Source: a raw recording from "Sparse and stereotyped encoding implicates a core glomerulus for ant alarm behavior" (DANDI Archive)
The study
The authors image the antennal lobe, the brain's first smell centre, in living clonal raider ants (Ooceraea biroi) while giving one odour, to ask how alarm pheromones are represented across glomeruli and how alike this is between individuals.

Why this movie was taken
It is one recording of many, covering alarm pheromones, general odorants and a paraffin oil control; it was not chosen for what it shows and may be uneventful. A worker 97-104 days into adulthood receives the alarm pheromone 4-methyl-3-heptanone (3%) from 2.3 to 7.3 s. Olfactory sensory neurons express GCaMP6s (brighter when calcium rises); their axons end in the glomeruli. Two-photon imaging of the right lobe; up is lateral, right is anterior, though the picture may be rotated or mirrored. Left panel: fluorescence, dim planes brightened. Right panel: rise over the first two volumes, black 0% or less to white +164%; falls are not shown. Both are maximum projections of 8 planes, 15 µm apart, 35-140 µm deep, so depth is lost. Sideways movement was corrected plane by plane; depth drift and bleaching were not, and movement can give speckle, patches or bright edges at right. 40 frames, about 1.2 s apart, 0 to 47.18 s; 0.385 µm per pixel.

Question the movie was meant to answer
Does calcium in the olfactory axons change with this odour, and if so where, when and for how long?

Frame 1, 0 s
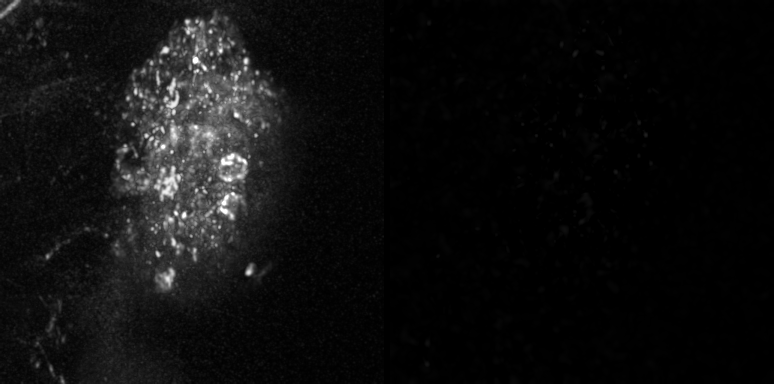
The olfactory sensory neurons are at rest, before any pheromone reaches the antenna. Their cell bodies lie in the antenna, and GCaMP6s in their axons marks where these enter the antennal lobe and branch into glomeruli. In insects, neurons sharing an odorant receptor usually converge on the same glomerulus, so an odour's identity becomes a pattern of active glomeruli. Clonal raider ants have about 500, an expansion typical of ants. Odorant binding depolarises the neurons, spikes invade the terminals and calcium enters, driving transmitter release onto projection neurons and local interneurons, which carry no sensor here.

Resting GCaMP6s fluorescence outlines the lobe as an oval mass of axon terminals. Bright rings, two of them near its anterior edge if the stated orientation holds, are probably individual glomeruli with terminals concentrated in their rims. The many small bright points may be axonal swellings or bundles; resting brightness depends on sensor level as well as calcium, so it does not show which are active. The rise map is almost empty, with only faint specks, as expected since this volume helps define the baseline.

The 4-methyl-3-heptanone pulse, due at 2.3 s, will test whether this alarm pheromone recruits few glomeruli or many, and for how long.

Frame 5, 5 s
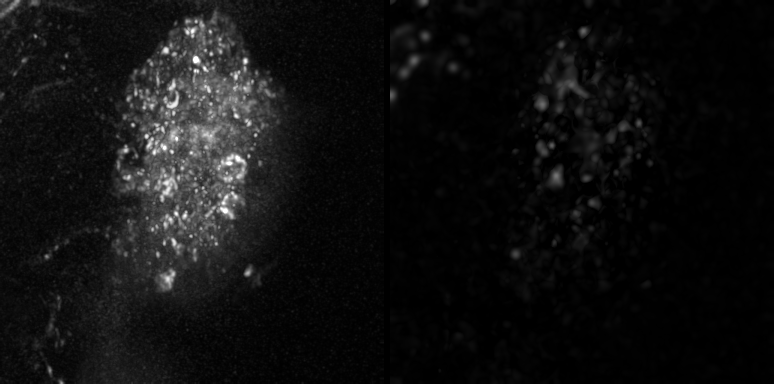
The alarm pheromone has probably begun to recruit its first sensory axons, although most of what changes in the lobe is movement. Scattered rises appear at about 2.4 s, barely after the pulse begins. The strongest compact patch, in the posterior half, nearly vanishes at 3.6 s and returns in the same place at 4.8 s. Axons driven by a steady odour would be expected to hold or build their calcium, and GCaMP6s decays too slowly to favour such flicker.

Over the same interval, the two anterior rings lose some brightness and definition, as if partly leaving the imaged planes. At 4.8 s rises also appear outside the lobe, where few terminals lie. The ant may be moving, spontaneously or in reaction to the alarm signal; this recording cannot say which.

One compact posterolateral spot behaves differently. It stays near baseline through the scatter at 2.4 and 3.6 s, then gains about 50% at 4.8 s, about 2.5 s into the pulse. Odour-driven calcium entry explains that timing better than the shift does, though one volume cannot prove it. A forked rise near the lateral end persists through all three volumes, but its branching shape does not resemble a glomerulus.

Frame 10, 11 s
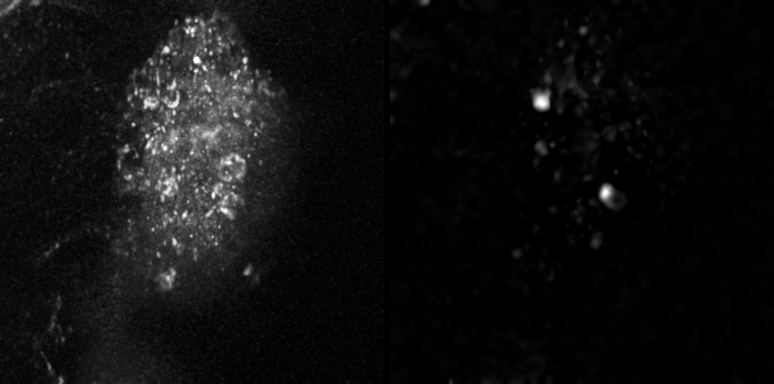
The alarm pheromone now recruits a sparse set of sensory axons: two compact sites gain calcium and hold it. The posterolateral site more than doubles its fluorescence by 6 s. The anteromedial one follows, weak at 6 s and strong by 8 s, and both peak near 10 s at about 150% above baseline. Both stay bright through 11 s, more than 3 s after the pulse. Lingering odour, continued firing and slow GCaMP6s decay could each contribute. Each site is about 6 to 7 µm across, smaller than the large ring but plausible for a small glomerulus or part of one.

The scattered rises inside and outside the lobe are strongest around 7 s, then mostly fade, as if the tissue had partly returned in depth. The two sites strengthen through that recovery, so movement explains them poorly. The forked rise weakens with the scatter, making it a poorer candidate.

The anteromedial site has a bright core lying between the two anterior rings, and a dimmer part that spreads onto the smaller, more medial ring. It could be one unevenly active glomerulus or two neighbours overlapping in the projection.

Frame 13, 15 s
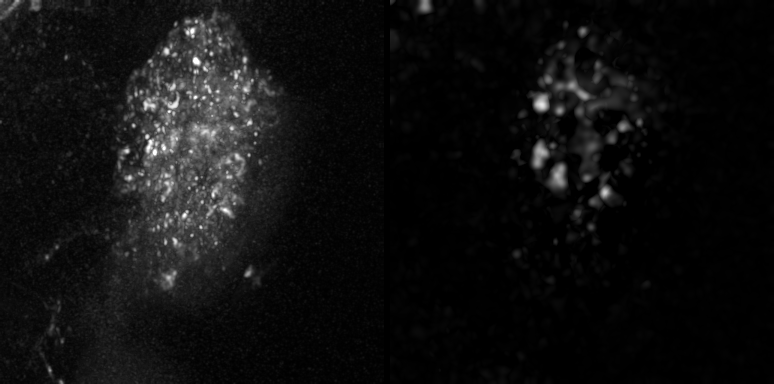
The two sites recruited by the alarm pheromone are now losing calcium signal, about 5 to 8 s after the pulse. The posterolateral and anteromedial sites both stay above baseline but dim between 12 and 15 s, with the anteromedial site's weaker half fading alongside its core. Falling sensory firing, calcium extrusion and slow GCaMP6s unbinding would produce such a decline, though the tissue also appears to be shifting in depth again, so this is not a clean decay time.

Over the same volumes the large anterior ring loses definition, the forked rise returns, and signal grows in tissue outside the lobe, posterolaterally. The broad new rises in the lobe are therefore more probably movement than a second wave of activity. Two posterior patches are harder to dismiss: one grows steadily from 11 s, the other mainly from 13 s. Late-recruited axons remain possible, but their growth alongside the shift favours displacement. If the tissue returns, genuine responses should outlast the scatter.

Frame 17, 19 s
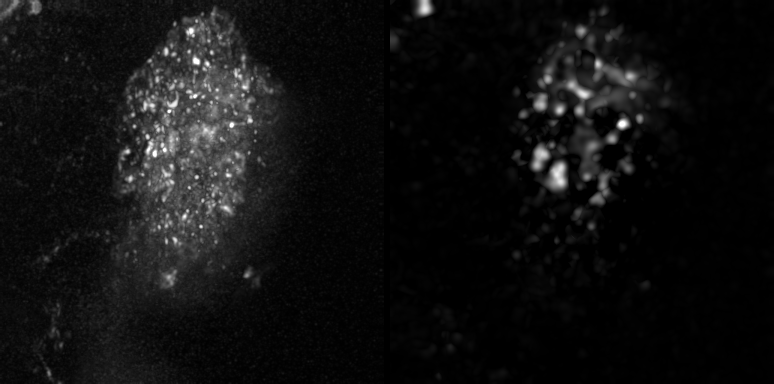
The two sites recruited by the alarm pheromone keep losing calcium signal, now about 12 s after the pulse, but at different rates. The anteromedial site's bright core drops most between 16 and 17 s, and by 19 s it barely stands out from its neighbours. The posterolateral site fades more gradually and is still almost 100% above baseline, well over half its peak. Both decline while much of the lobe brightens, as expected if odour-driven firing is tapering and calcium is being cleared. The slow posterolateral fall suggests that some firing or raised calcium outlasts the pulse. Drift could still exaggerate the fall, particularly anteromedially, where the adjoining rings have also blurred.

The tissue has not returned in depth. The forked rise, the signal beyond the lobe's posterolateral edge and a small anterior spot all strengthen together, 8 to 12 s after the odour ended. The spot matches a bright point becoming clearer in the fluorescence, probably an axonal swelling entering the imaged planes. The two posterior patches persist, the more medial one brightening, so displacement remains likelier than late recruitment.

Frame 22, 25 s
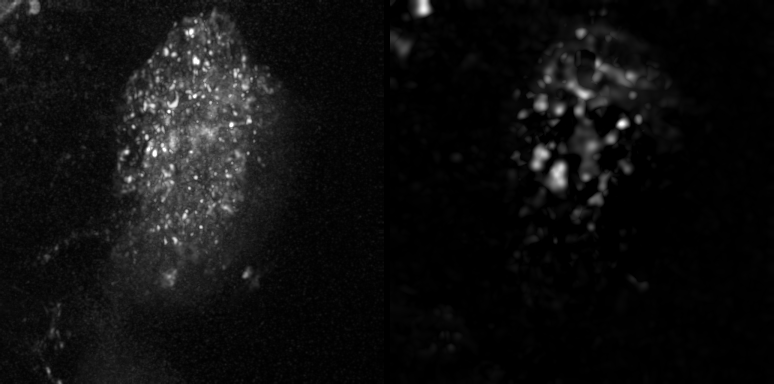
The sensory axons show no new response over this interval, and the two recruited sites now separate clearly in time. The posterolateral site dims only slightly and is still about 80% above baseline, roughly half its peak, 18 s after the pheromone ended. The anteromedial site has lost most of its signal and is no longer separable from its neighbours. Slow calcium clearance alone would be surprisingly long for the posterolateral axons, so they may still be firing, but displaced tissue could contribute.

The rest of the pattern is nearly frozen: the forked rise, the anterior spot and the two posterior patches keep their shapes and places, the patches varying without a clear trend. Such persistence probably means the tissue has settled at a shifted depth, placing different axon segments in the imaged planes. The rise beyond the lobe's posterolateral edge also persists, and a fainter one beside it grows. The hazy rise anterolaterally fades by 25 s, perhaps from a small further shift, while the main displaced features stay.

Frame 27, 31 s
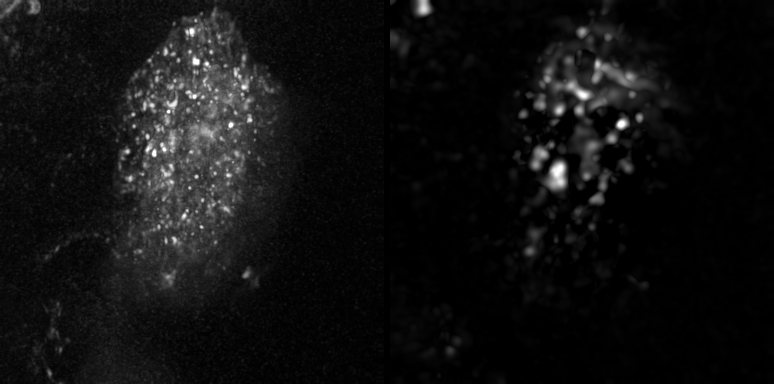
The sensory axons give no convincing second response 18 to 24 s after the pheromone ended. The posterolateral site continues its slow decline, from about 80% to about 70% above baseline, and the anteromedial one remains indistinct. The first response therefore fades unevenly between the two sites, although displaced tissue still obscures the true baseline.

A new small rise appears near the lobe's posteromedial edge at 28 s, reaches about 50% by 29 s and holds there through 31 s. It coincides with a bright point appearing in the fluorescence. A brief burst of spontaneous firing would be expected to start fading, so a swelling moved into the imaged planes is likelier, though sustained local firing is possible. Faint rises also strengthen in the separate processes posteromedial to the lobe, and the anterolateral haze partly returns, both consistent with a further small depth shift. The more medial posterior patch is at its dimmest near 28 to 29 s, then brightens by 31 s, while its neighbour stays lower. Their divergence argues against one uniform cause; local activity is possible, but tissue tilting or deforming would also affect neighbouring terminals differently.

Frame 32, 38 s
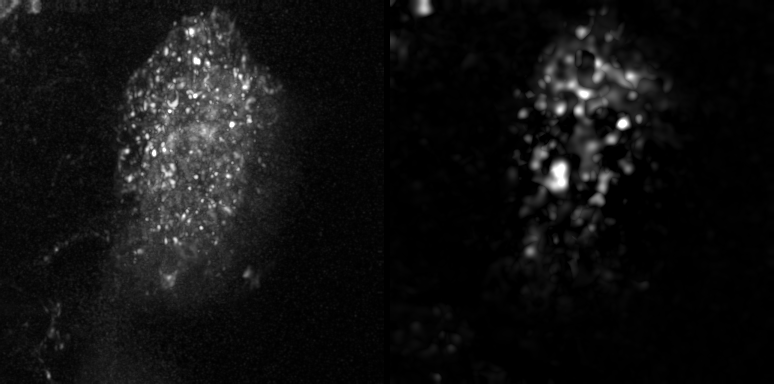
The sensory axons still show no distinct second response 24 to 31 s after the pheromone ended. The posterolateral site remains weakly but separably raised, near 60% above baseline, and is levelling off rather than returning to rest. The anteromedial site shows no separable response of its own; nearby displaced rises now overlap its place. The displaced tissue still prevents a clean measure of either baseline.

The more medial posterior patch brightens modestly by 38 s, while its neighbour stays weaker. The small anterior spot and several lateral spots brighten over the same last few volumes, and the forked rise becomes more patchy. Axons tuned to different odorants could fire together spontaneously, but this scattered, shared change more probably reflects another slight movement in depth, bringing different swellings and axon segments into the imaged planes. The separate processes posteromedial to the lobe fluctuate without a lasting rise, which also argues against a uniform increase in calcium. Local activity in the medial patch remains possible, but its timing gives no clear link to the odour.

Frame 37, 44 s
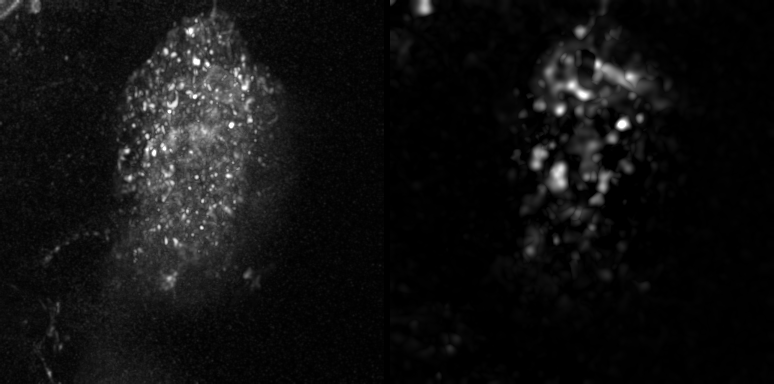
The sensory axons give no new response 31 to 36 s after the pheromone ended. The posterolateral site holds a weak plateau, about 55 to 60% above baseline, while the anteromedial site has no distinct rise of its own. Either the posterolateral axons keep a raised calcium level long after the pulse, or the displaced tissue now sets a false baseline there.

The main change is in the more medial posterior patch, which loses signal gradually from 38 s and is clearly dimmer by 44 s, while its neighbour becomes slightly brighter. Calcium clearing after a spontaneous bout of firing could produce such a decline over several seconds. However, the opposite change next door fits better with terminals moving slightly in depth, some leaving the imaged planes as others enter. The broad, weak band just medial to the forked rise also fades by 44 s, while the fork's anterior arm and the small anterior spot stay bright. Local activity in the medial patch cannot be excluded, but its rise and fall so long after the odour give little reason to count it as part of the alarm response.

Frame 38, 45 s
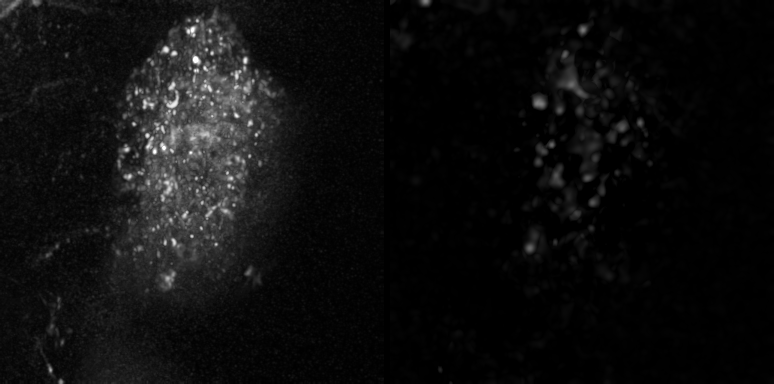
The tissue has probably jumped back toward the depth it had around 6 to 8 s, because rises that had lasted about 30 s collapse together within one volume. The forked rise loses nearly all of its anterior arm and most of its brightness, the small anterior spot dims sharply, and both posterior patches weaken. The structure beyond the lobe's posterolateral edge mostly disappears from the rise map. The central haze falls by more than half. Thin processes come into view outside the lobe, while the large ring and the central terminal cluster become slightly better defined.

Axons of different receptor types would be unlikely to clear calcium in such unison, especially with slow GCaMP6s. This strengthens the view that most of the late rises were displacement, including the medial patch and the haze.

The jump also gives the best late look at the two recruited sites. The posterolateral site stays about 60% above baseline, barely altered while its surroundings collapse, so raised calcium there, 37 s after the pulse, is more credible than displacement alone. The anteromedial site is almost at baseline, so its response has probably ended. The return in depth is partial, so neither value is exact.

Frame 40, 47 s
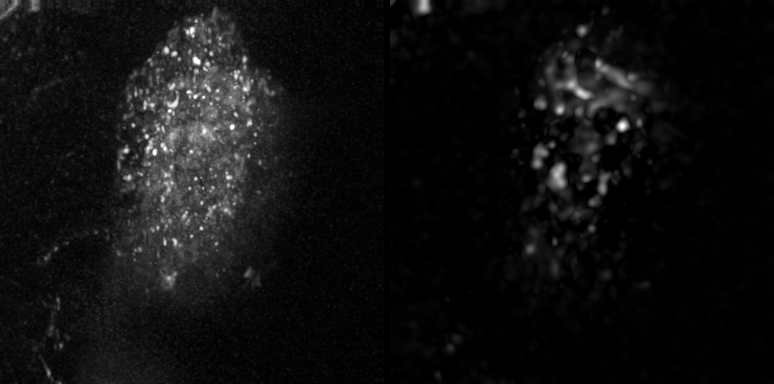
The tissue probably moves back to the displaced depth, rather than the sensory axons firing together. The partial return seen at 45 s holds through 46 s, with only slight changes. By 47 s the familiar late pattern is back: the forked rise regains its anterior arm, the small anterior spot and both posterior patches brighten, and so does the structure beyond the lobe's posterolateral edge. The central haze recovers much of its earlier signal with them, so it too is probably displacement.

The same set of rises switching off and on together is strong evidence for displacement. The recruited posterolateral site does not follow them: it stays near 60% above baseline at both depths. Persistent calcium in those sensory axons explains this better than a swelling entering and leaving the imaged planes, although a residual depth error cannot be excluded.

The recording ends without a clear second response. Its best evidence is a sparse calcium rise at two sites during and shortly after 4-methyl-3-heptanone: the anteromedial one transient, the posterolateral one decaying to a plateau that probably outlasts the recording. Weaker responses may be hidden.

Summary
Olfactory sensory neurons send axons from the antenna into antennal-lobe glomeruli. Odorant binding makes them fire, and calcium entering their terminals brightens GCaMP6s and drives transmitter release. At rest (0 s), the terminals outlined the lobe and a few ring-like, probable glomeruli. The 4-methyl-3-heptanone pulse (2.3 to 7.3 s) was followed by calcium rises at two compact sites. The posterolateral site rose from 4.8 s; the anteromedial one was weak at 6 s and strong by 8 s. Both peaked near 10 s at about 150% above baseline. The anteromedial site fell to half its peak by about 17 s and was indistinct by 19 to 25 s. The posterolateral site took until about 26 s to halve, then levelled near 60%.

Scattered early rises were probably movement. From about 12 s, a depth shift probably produced most other rises. Many collapsed together at 45 s and returned at 47 s, as expected if tissue left and re-entered the imaged planes.

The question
Yes, probably: calcium rises in sensory axons at two sites, one posterolateral and one anteromedial between the two anterior rings. The best evidence is from 6 to 11 s, when both strengthened or held while the movement signal faded. Both sites also responded in a 48% recording from the same ant, in the same order, while a paraffin oil recording from another ant showed no compact, sustained rise. Two sites fit the sparse code reported for this pheromone, a median of two responding regions in two-month-old workers (PMC11265976). Duration differs. At 45 s, when the tissue briefly matched its earlier depth, the anteromedial site was almost at baseline but the posterolateral one was still about 60% above it, so its response probably outlasts the recording. Residual displacement keeps that value uncertain, the joint switching at 45 and 47 s shows why other late rises should not be counted, and weak responses or decreases could be missed.

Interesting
First, the anteromedial site strengthened later and ended sooner. The same contrast appears at 48%, where the anteromedial rise returned to baseline by about 40 s but the posterolateral one stayed high to the end. Their neurons may differ in receptor affinity, adaptation or odour clearance. My confidence is moderate that the difference is real, in this one ant, and low about its cause; repeated pulses with a calcium-insensitive reference fluorophore would test it.

Second, the first probable movement appeared at 2.4 s, as the odour began. Alarm pheromone could provoke it, but similar scatter appeared at the same moment with paraffin oil in another ant and hardly at all with 48% pheromone in this one. An air-flow change or spontaneous movement is therefore as likely. Confidence is low; filming the ant during randomised pheromone and paraffin oil trials would show whether movement follows the pheromone.

Third, the posterolateral site barely changed through both depth jumps while its surroundings, including the central haze, switched off and on. Prolonged firing after a brief alarm signal could keep an ant's alarm circuits primed, but that is a guess. I am moderately sure the signal persisted; longer recordings with finer depth sampling would show when it ends.

